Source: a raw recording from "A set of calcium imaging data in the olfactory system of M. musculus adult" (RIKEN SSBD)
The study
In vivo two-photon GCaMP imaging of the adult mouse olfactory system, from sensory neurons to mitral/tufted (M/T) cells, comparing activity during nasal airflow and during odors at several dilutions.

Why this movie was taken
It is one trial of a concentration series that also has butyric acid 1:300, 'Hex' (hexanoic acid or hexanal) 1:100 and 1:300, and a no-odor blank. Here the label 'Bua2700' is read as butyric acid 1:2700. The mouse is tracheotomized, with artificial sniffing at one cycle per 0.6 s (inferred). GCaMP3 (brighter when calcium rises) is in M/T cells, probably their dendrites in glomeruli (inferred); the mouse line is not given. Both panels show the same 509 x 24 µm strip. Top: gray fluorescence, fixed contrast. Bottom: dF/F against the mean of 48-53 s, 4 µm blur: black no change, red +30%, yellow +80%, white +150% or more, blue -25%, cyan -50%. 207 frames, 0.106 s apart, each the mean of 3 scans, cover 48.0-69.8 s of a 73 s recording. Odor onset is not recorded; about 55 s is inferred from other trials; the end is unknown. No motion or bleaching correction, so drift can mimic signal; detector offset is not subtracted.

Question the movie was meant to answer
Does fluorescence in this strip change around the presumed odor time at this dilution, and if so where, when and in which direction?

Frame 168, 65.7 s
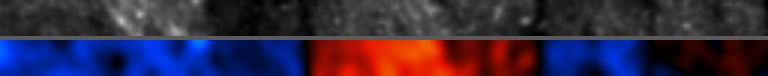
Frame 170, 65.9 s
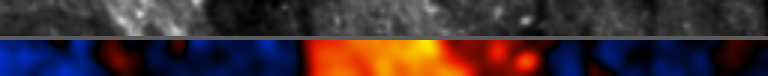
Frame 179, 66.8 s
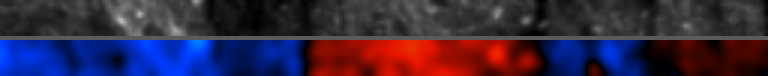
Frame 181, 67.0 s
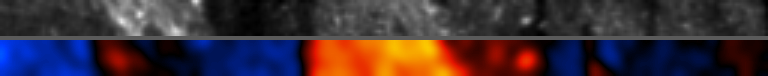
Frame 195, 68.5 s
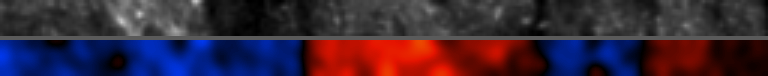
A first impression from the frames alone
A fully decayed odor response returns seconds after the presumed stimulus end. Frames: this tissue reaches about +120-130%, fades nearly to baseline by 60.9 s, then brightens again from about 64 s to a sniff-paced +15-30%, clear at 65.4 and 66.6 s, while tissue on both sides of the strip is below baseline. The notes report similar late rises after other odor trials but not the blank. Inference: release from inhibition, recovery of adapted receptors while odor lingers, or delayed recurrent excitation could reactivate it. Its early fading during odor together with late return fits inhibition or adaptation being lifted better than simple washout.

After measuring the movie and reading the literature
Faded smell response returns after odor ends
One patch of a mouse's smell centre responds to odor, fades, and about two to five seconds after the odor seems to stop becomes active again in time with each sniff; this happened in 4 of 4 odor trials at this one site and in 0 of 1 blank trials, and the cause is untested.

What is untested comes first. These files cannot show why the response returns: there is no recording of sensory terminals, no odor trace, no blocker, and one trial per condition at one site. Odor end, about 61.5 s, is inferred from other patches.

What is seen is firm. The patch beyond the middle territory's border responds strongly at 55 s, fades while odor is apparently still on, and becomes active again later. In the main movie it falls to +3% at 63.9 s and climbs to +21%, about 12 baseline standard deviations above the trough by its late mean. The return occurs in 4 of 4 odor trials and 0 of 1 blank. Frame averaging, at 0.106 s, cannot make a rise lasting seconds, and the gray panel gives the same half-rise times as the colored one. The narrow strip does hide what happens above and beside it, and axial focus cannot be measured. Bleed is unlikely: the patch follows sniffing about 98 degrees later than its bright neighbor in both butyric trials, and that neighbor is at baseline in both Hex returns.

The return is not equally local in all trials. In butyric acid, 8 and 10 of 96 blocks rise, all in or bordering the patch. In Hex, 41 and 37 rise, including territories that had been suppressed. Part of the Hex rise may therefore belong to a wider post-odor recovery, although the left territory recovers nearly 2 s earlier.

Three explanations remain close. Sensory input that recovers from adaptation or overdrive while odor lingers gets about 38%. It fits the early fading, the near loss of sniff modulation after odor in both Hex trials, and the later return at stronger butyric acid (66.76 against 65.17 s). Against it, modulation was not lost in either butyric trial, nor during odor, and the Hex dilution order depends on the measure: half-rise agrees, trough time is reversed. Release from inhibition gets about 33%; the broad Hex recovery supports it and the butyric confinement does not. A heightened response to airflow itself gets about 15%: in both Hex trials the returned sniff phase equals that before odor, but in butyric acid it is 46-51 degrees earlier.

The kind of event is known. PMC8474650 found on-and-off responses in 28 of 500 mitral/tufted glomerular measurements and no such complexity in input, which counts against my preferred locus. PMC13066794 describes long OFF activity, mainly in glomeruli that were not ON. What I did not find is a gap of seconds that lengthens with concentration, and here that rests on one butyric pair. The source paper was not readable and may plot these trials.

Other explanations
Release from inhibition or a bulb OFF response, about 33%. For: in both Hex trials about 40% of the strip rises after odor (41 and 37 of 96 blocks), including left and R2; Hex target falls to -5%; published OFF responses occur in output glomeruli. Against: the left territory recovers at about 61.8-62.0 s and the target at 63.7 s; in butyric trials only the target rises; the right neighbor stays below baseline during the return in 3 of 4 trials.
Enhanced airflow response after recovery, with no odor, about 15% (raised). For: in both Hex trials the returned sniff phase equals the pre-odor airflow phase (117 against 117 deg, 167 against 161). Against: in both butyric trials it is 46-51 deg earlier than before odor; amplitude is 3-8 times baseline; no such rise in the blank, though the blank gave this patch no odor to recover from.
Delayed recurrent or cortical excitation, about 7%; untested.
Delivery artefact, such as a valve or second puff, about 4%: the broad rise in Hex leaves room for it; different times between trials and between patches, and the flat blank, speak against it.
Focus, bleed or scaling, about 3%: small in-plane shift, phase difference, 4 of 4 recurrence and gray agreement speak against it; axial focus untested. A neighbor regression left the rise (0.246 to 0.347 in the main movie) but its coefficients were unstable, so it carries little weight.
Monotonic washout alone is excluded by the second rise.

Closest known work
Nearest, opened: PMC8474650. Two-photon imaging of mouse mitral/tufted glomeruli: 28 of 500 output measurements had both an on and an off response; complex dynamics were not seen in input. Same: on then off in one output glomerulus. Left as new: a gap of seconds before a sniff-locked return at one site with two odors, and a later return at the stronger butyric dilution (one pair of trials). The passages read do not discuss these; its extended figure was not viewed.
PMC13066794 (opened): long OFF responses in mouse mitral/tufted dendrites, attributed to release of inhibition; ON and OFF sets nearly exclusive, whereas this patch is both. Concentration dependence listed as untested.
PMC8059884 (opened): diverse and biphasic glutamate drive; no delayed return in passages read.
PMC7198493 (opened): sensory neurons lacking OMP fall silent by depolarization and can recover in seconds; heterozygous neurons keep firing, so it shows only that the mechanism is possible.
PMC6397952 (opened passages): mitral/tufted responses to concentration decrements, on single-sniff time scales.
PMC4585128 (not opened): habituation reflecting reduced peripheral input.

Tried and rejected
Withdrawn from my first version: that sniff pacing is lost while odor is on (false in detrended data); that the dilution order holds for both odors (clear only for butyric); a shift of 0.12 um (correct value about 0.36 um); that no broad post-odor recovery exists (present in both Hex trials).
Tried: bleed from the middle (rejected in butyric by phase, in Hex because the middle is at baseline); neighbor regression (unstable, not relied on); spatial match of return to early response (0.92, 0.88, 0.80, but 0.46 in the main movie and 0.54 in the blank, so not relied on); lateral drift; color scale (gray agrees). Target-middle correlation after 62 s was negative in all four odor trials, supporting no bleed.
The blank is not flat everywhere: A, right and 4 of 96 late blocks in A change, but not the target. An extra trial was not in the list; no searches remained at a check.

